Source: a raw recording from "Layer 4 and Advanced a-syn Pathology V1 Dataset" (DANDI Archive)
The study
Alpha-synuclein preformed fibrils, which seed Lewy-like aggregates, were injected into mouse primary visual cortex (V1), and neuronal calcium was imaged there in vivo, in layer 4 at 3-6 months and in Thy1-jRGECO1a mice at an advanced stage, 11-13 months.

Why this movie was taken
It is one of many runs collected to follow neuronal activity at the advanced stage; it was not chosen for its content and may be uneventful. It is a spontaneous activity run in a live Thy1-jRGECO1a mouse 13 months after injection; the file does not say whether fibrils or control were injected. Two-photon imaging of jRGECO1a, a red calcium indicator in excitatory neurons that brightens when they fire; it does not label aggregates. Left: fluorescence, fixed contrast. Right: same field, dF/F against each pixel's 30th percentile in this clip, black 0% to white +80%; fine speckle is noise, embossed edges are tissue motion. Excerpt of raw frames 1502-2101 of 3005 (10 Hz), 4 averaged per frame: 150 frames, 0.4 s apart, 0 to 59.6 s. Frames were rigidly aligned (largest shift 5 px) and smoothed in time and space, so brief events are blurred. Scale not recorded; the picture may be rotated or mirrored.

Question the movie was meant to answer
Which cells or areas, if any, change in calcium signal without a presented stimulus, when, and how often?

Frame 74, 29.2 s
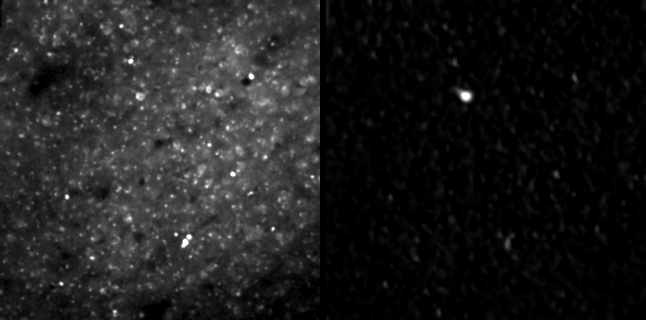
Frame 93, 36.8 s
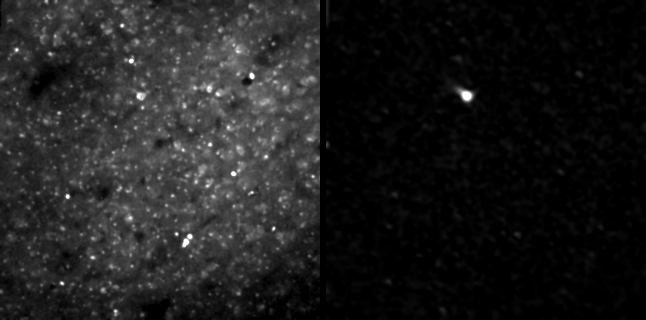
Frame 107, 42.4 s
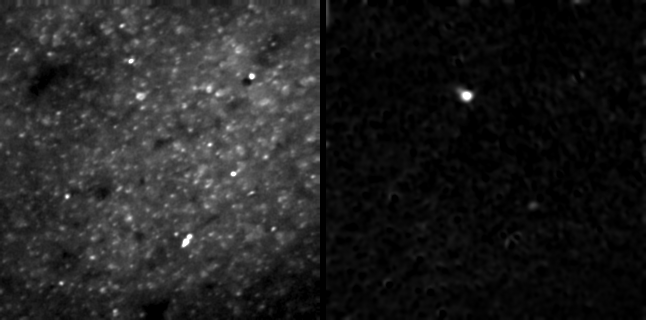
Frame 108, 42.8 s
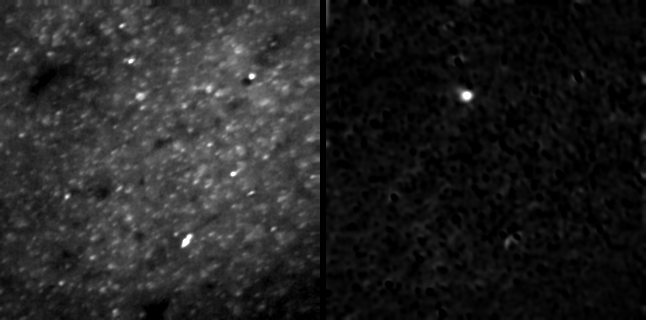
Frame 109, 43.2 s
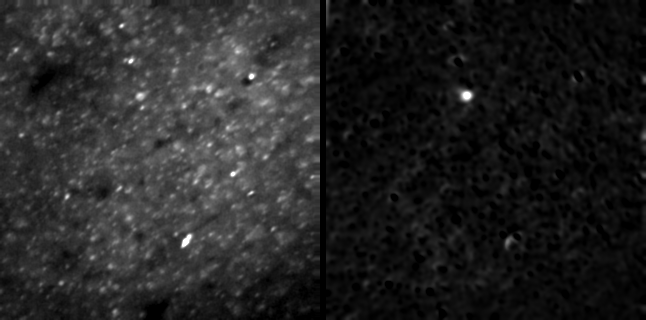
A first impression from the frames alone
A single neuron switches from baseline to high calcium and stays there for at least 32 s. Frames: the cell is at baseline for 26 s, ramps up over about 1.5 s, then stays above the +80% display limit at every sampled moment to the end. The same soma brightens in the raw image and outlasts every movement. Established: in this mouse line jRGECO1a signals halve in 0.1-0.2 s after a response (PMC6181368), so one burst cannot explain this. Inference: the cell may be firing persistently on a plateau, be hyperexcitable, or be failing to control calcium. The dark core is weak evidence of health, because an indicator kept out of the nucleus says little about nuclear calcium. Treatment is unknown, so no link to synuclein can be made.

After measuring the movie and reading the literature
One neuron's calcium switches on and stays high
In a living mouse's visual cortex, one quiet nerve cell went to a high calcium level within about a second and was still there 32 seconds later when the clip ended, while no neighbour did the same; why it stayed high is not known.

What cannot be tested comes first: treatment, voltage, laser settings, and the cell's fate after the clip. This is one event in one cell.

The cell is nearly invisible for 26 s, a dark disc with a faint rim and no transient. At 26.4 s it begins to brighten, is near its full level by 28 s, and is still bright at 59.6 s. In linearised, unclipped pixels it averages about 95% above a baseline that includes neuropil and never falls below 82%. Its processes brighten with it.

The obvious artefacts fail. Surrounding tissue correlates at 0.984-0.988 before and after, against 0.990 between two earlier epochs; landmarks change by 0-3%, and nothing else by more than 7%, against 113% at the cell. Movement at 8 s did not reveal the cell. Averaging and smoothing blur about 1-2 s and cannot create a 32 s step, though excerpting hides its end.

It is unusual in the film available. In five other movies, 182 of 183 sites peaking above 20% lasted less than 10 s; the exception is in a movie whose sustained sites lie in fading material at the image edge. Those are five one-minute clips, so the true rate is unknown. The same cell could not be found in the mouse's other two runs.

Why did calcium stay up? The indicator halves in 110-180 ms in this mouse line, so one burst cannot explain it. I simulated random bursts through the same processing. Even 20 per second gave at least 14% ripple, with troughs below half the peak; the cell shows 4-5% and troughs at 81-84%. Ordinary irregular firing is therefore disfavoured, unless the indicator was saturating, which the linear simulation leaves out. That moves me to failed calcium control or early injury at about 0.5, with a steady or spikeless depolarisation at about 0.4. Against failure stand an early 13% sag and recovery in stable focus, no swelling, a process signal that falls late beyond control patches, and a size less than twice ordinary responses in another movie. All of this is inference.

The first reader's observation is confirmed, and the interpretation holds where it stays undecided. The dark core carries no weight, and no link to synuclein can be drawn.

The record links no paper, and searches found none. The nearest paper opened reports sustained calcium rises in neurons after stroke (PMC4857403); fibril-injected cortex shows larger transients with normal kinetics (PMC8643497). What remains new is one spontaneous instance with its onset recorded. Reading the run's remaining 900 frames would show whether it recovers.

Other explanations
1. Prolonged firing or plateau depolarisation, about 0.4. For: fast onset, processes take part, early sag and recovery, process signal falling before the soma. Calcium must be held up because the indicator halves in 110-180 ms in this mouse line. Against: irregular firing up to 20 events/s fails the ripple test, so it must be very fast, very regular, saturating or largely spikeless.
2. Focus shift or drift, about 0.03. Against: correlations, landmarks, soma outline visible beforehand, two movement bouts.
3. Display, averaging or excerpting artefact, about 0.01. Four-frame averaging and smoothing blur about 1-2 s and can hide ripple; they cannot make a 32 s step. Excerpting hides the end and any earlier episode. The step is also in linearised, unclipped left-panel data.
4. Non-neuronal cell or photoswitching of the red protein, about 0.03. Against: neuronal promoter; only one cell changed under uniform scanning. Not directly tested.
5. Slow decay after a single burst: excluded by the decay kinetics and a higher peak 6 s later.
6. Laser damage specifically: a subset of failed control; not testable, no laser power given.
7. A link to alpha-synuclein: not testable.

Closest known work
Nearest opened: PMC4857403 (passages), sustained rises of neuronal calcium in vivo. Same: individual neurons with prolonged high calcium. Differs: experimental stroke. What is left as new: one spontaneous instance, with its onset, in an aged mouse without a presented insult.
PMC8643497 (passages): awake somatosensory cortex 9 months after striatal fibrils; more frequent, larger transients with unchanged decay kinetics, slow fluctuations subtracted. No sustained plateau in the passages read.
PMC6181368 (passages): Thy1-jRGECO1a lines; half-decay 110-180 ms, nuclear-export tag, lysosomal accumulation, no nuclear filling. No such event in the passages read.
PMC11630621 (passages): plateau potentials with persistent firing for seconds in layer 2/3 pyramidal cells; rat prefrontal slices, muscarine.
PMC11452489 (passages): plateau depolarisations drive calcium signals in cultured neurons, much shorter; some without spikes.
PMC9736441 (passages): death of inclusion-bearing cortical neurons over days; no calcium result in the passages read.
PMC7072216 and PMC387267 (abstracts only, not opened): persistent firing in CA1 cells; long calcium surges in astrocytes.

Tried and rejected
- Focus or drift: sharpness, image correlation, landmarks, rejected.
- Display clipping: unclipped pixels agree.
- Swelling: none.
- Recruited neighbours: no 7-px patch above 11% at onset, 99.9th percentile 6.5%.
- Ordinary irregular firing: disfavoured by simulation. This reversed my first draft, which put firing ahead.
- My earlier statement that ripple barely exceeds landmarks was relative to total fluorescence; relative to the evoked signal it is 2-5 times landmark noise, part of it from movement at 43 s and filter edges. This counts mildly for activity.
- Process leading soma: about 44% of its plateau level in frame 68 against 25% for the soma, unsafe at 0.4 s frames.
- Same cell in other runs of mouse 1161: no field match.
- Nuclear filling: not resolvable.

